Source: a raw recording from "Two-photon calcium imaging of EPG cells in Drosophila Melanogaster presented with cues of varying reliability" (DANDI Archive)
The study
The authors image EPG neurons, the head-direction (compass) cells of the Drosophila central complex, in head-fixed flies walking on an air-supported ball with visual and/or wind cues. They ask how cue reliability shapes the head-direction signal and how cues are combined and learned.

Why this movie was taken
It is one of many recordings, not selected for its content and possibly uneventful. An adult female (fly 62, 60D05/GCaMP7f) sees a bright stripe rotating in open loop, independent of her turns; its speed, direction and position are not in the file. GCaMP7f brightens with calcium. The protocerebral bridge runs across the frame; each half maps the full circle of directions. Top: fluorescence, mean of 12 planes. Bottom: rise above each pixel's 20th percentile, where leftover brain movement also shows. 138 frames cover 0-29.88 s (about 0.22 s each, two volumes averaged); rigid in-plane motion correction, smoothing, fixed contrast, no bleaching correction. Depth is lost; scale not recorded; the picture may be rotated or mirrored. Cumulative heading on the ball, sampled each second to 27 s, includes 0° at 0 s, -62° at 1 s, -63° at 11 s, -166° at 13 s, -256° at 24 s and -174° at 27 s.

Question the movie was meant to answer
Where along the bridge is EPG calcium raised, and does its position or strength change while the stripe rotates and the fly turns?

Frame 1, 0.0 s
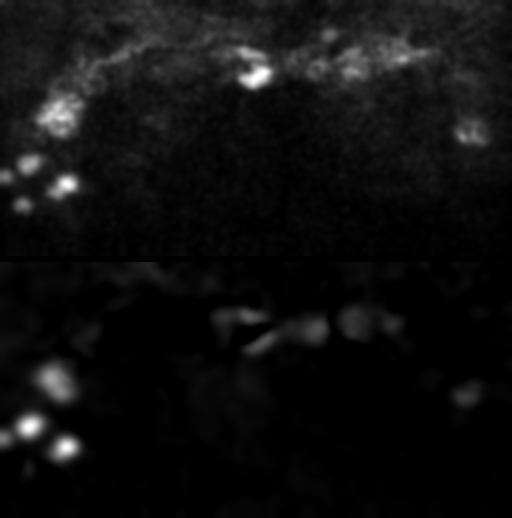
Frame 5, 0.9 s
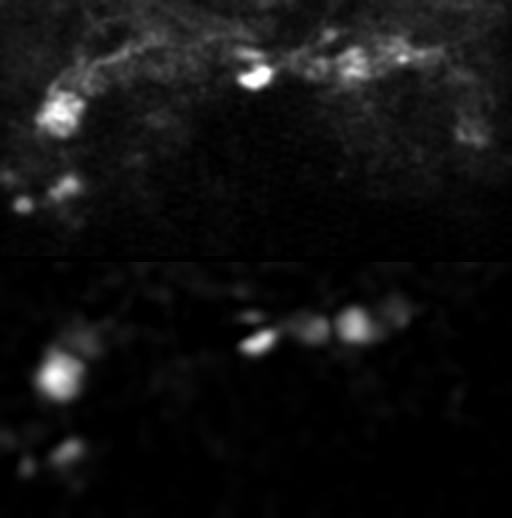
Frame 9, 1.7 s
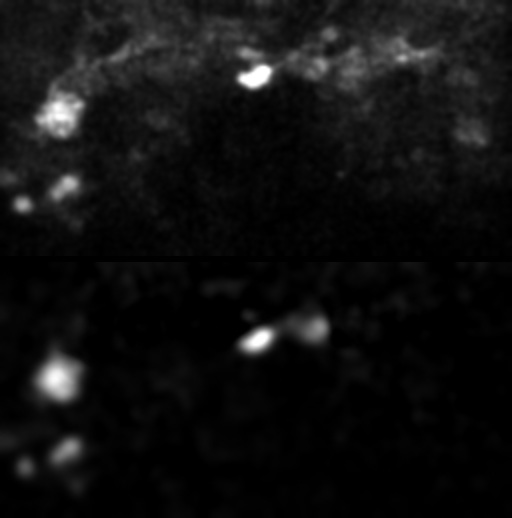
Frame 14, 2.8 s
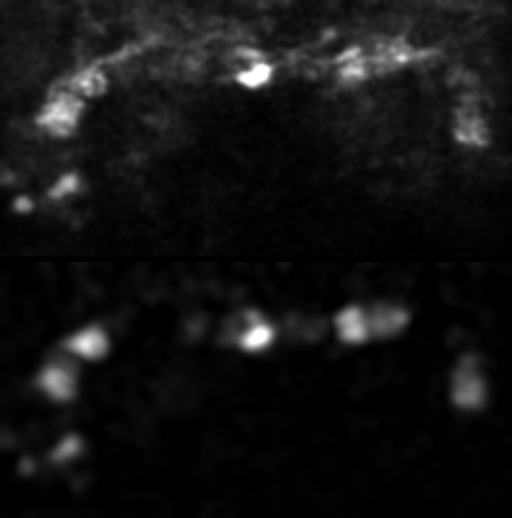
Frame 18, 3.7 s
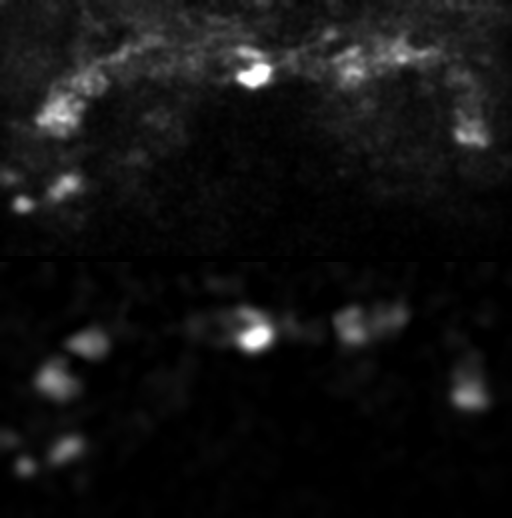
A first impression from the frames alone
The EPG bump is paced at about 3.8 s independently of the fly's turns. The inner neighbour switches on near 2.4, 5.9, 10.0, 13.7, 17.4, 21.2, 25.1 and 28.8 s (kymograph and earlier notes), and the other half shifts with it. Sampled heading drifts and even reverses without changing this beat. Visual input is known to anchor the EPG bump, so the open-loop stripe is the likely pacemaker. The stripe's speed is not in the file, so that cause is inferred.

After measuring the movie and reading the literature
A circling stripe probably paces the fly's compass
Activity in one fruit fly's compass neurons shifts with a beat of about 3.8 seconds, with extra shifts half-way between, probably because a bright stripe circles the fly once per beat or twice per beat, an influence of vision already known from earlier work.

The fly's compass neurons hold a bump of activity on an internal map of direction. Landmarks and the fly's own turns both push it. Here a stripe circles regardless of her turns, and the first reader saw a 3.8 s beat and suspected the stripe.

The decisive tests, alignment with the stimulus log and darkness, cannot be run here, so the cause is inferred. One measurement also went against the simple reading: when all onsets are used, 3 of 3 glomeruli fit 1.9 s better than 3.8 s. The reader's regular list leaves out the half-way shifts. By power, however, 3.84 s is the strongest rhythm, about five times the 1.89 s peak, and 7 of 8 glomeruli show it. So there is a 3.8 s beat with half-way shifts. Repeated frames, bleaching and residual movement do not account for it, and neither averaging two volumes nor projecting 12 planes could produce it.

The word "paced" applies to timing. Full rotations occur in only 2 of 7 beats here and in 5 of 36 over four movies. Independence from turns is partly shown. The expected period appears while the fly hardly turns in 3 of 4 rhythmic movies, with heading within 15, 3 and 11 degrees, but not in the same fly's other block. Rhythm strength rises with turning (r 0.43-0.82), and turning in this movie has power near the same frequency.

Related periods recur in 3 of 4 other open-loop movies: 3.83, 3.88 and 1.91 s. A fifth open-loop recording, of a third fly, has no clear beat, and the one closed-loop movie has neither period. The paper's Methods list 90 and 180 deg/s among seven speeds. The measured 94 and 189 deg/s are 4-5% too fast, and finding only two of seven speeds is odd. I put the stripe as pacemaker at about 85%, one revolution per beat at about 60% and two at about 25%; turning and an intrinsic rhythm share most of the rest. Opposite rotation in two blocks of one fly is only suggestive.

This is ordinary biology. Fisher et al. 2022 already report that the bump follows an open-loop bar inaccurately, which they attribute to conflict with self-motion. The source paper ran this experiment, and its Methods assign it to Extended Data Fig. 7 bottom, which I could not see. What may be left is that a fast stripe sets the bump's timing without carrying it all the way round. That is unproven, and may already be in that figure.

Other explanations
(a) Stripe at about 1.9 s per turn, bump often skipping alternate passes in main, 038 and 106: about 25%. For: unselected onsets favour 1.9 s (3 of 3 glomeruli); every open-loop movie but 038 has a listed peak near 1.9 s, and 038 a small one in the plot. Against: power at 3.84 s is about five times higher in main; fitted whole-clip bump rate is 94 deg/s in main and 92 in 106. A non-sinusoidal bump also gives a half-period peak.
(b) Self-motion or optomotor turning: about 7%. For: turn power near 0.28 Hz in main, rhythm stronger with turning, absent in still 038. Against: clear beat in 106 and 103 with heading within 3 and 11 deg.
(c) Intrinsic ring or neuromodulatory rhythm: about 7%. For: the same two related periods in two flies, and only two of seven listed speeds. Against: fly 68 changes from 3.88 to 1.91 s between blocks; closed-loop fly lacks it, though it is a different fly, n = 1. Darkness not available.
(d) Brain movement or processing: under 1%.

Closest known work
Nearest: PMC9729112 (Fisher et al. 2022; opened by passages). Same: bar rotated in open loop, EPG bump carries information on bar position but follows inaccurately, attributed there to conflict with self-motion; bump amplitude rises with rotational speed. Differs: ellipsoid body, about 18 deg/s, dopamine-neuron manipulation. Left as new: only the details at faster rotation (half-way shifts, few complete rotations), which the source paper's unseen Extended Data Fig. 7 may contain.
PMC12321575 (source; opened in parts): same experiment, seven speeds.
PMC4704792 and PMC7753972: tried, not in the open collection; leads only.
PMC5440168 (Turner-Evans 2017): not opened, abstract only; angular-velocity integration in this circuit.

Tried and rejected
Template demodulation rejected: built from the beat frequency, and failed on 106. Principal-component phase replaced by half-bridge spatial phase. The eight-onset fit is kept only as a description, since unselected onsets favour 1.9 s. My earlier argument from opposite rotation directions is reduced to suggestive. The idea that rotation starts when the fly moves failed in 3 of 4 movies. Doubling the time base to fit 60-s blocks rejected by inference: about 47 deg/s is not a listed speed.

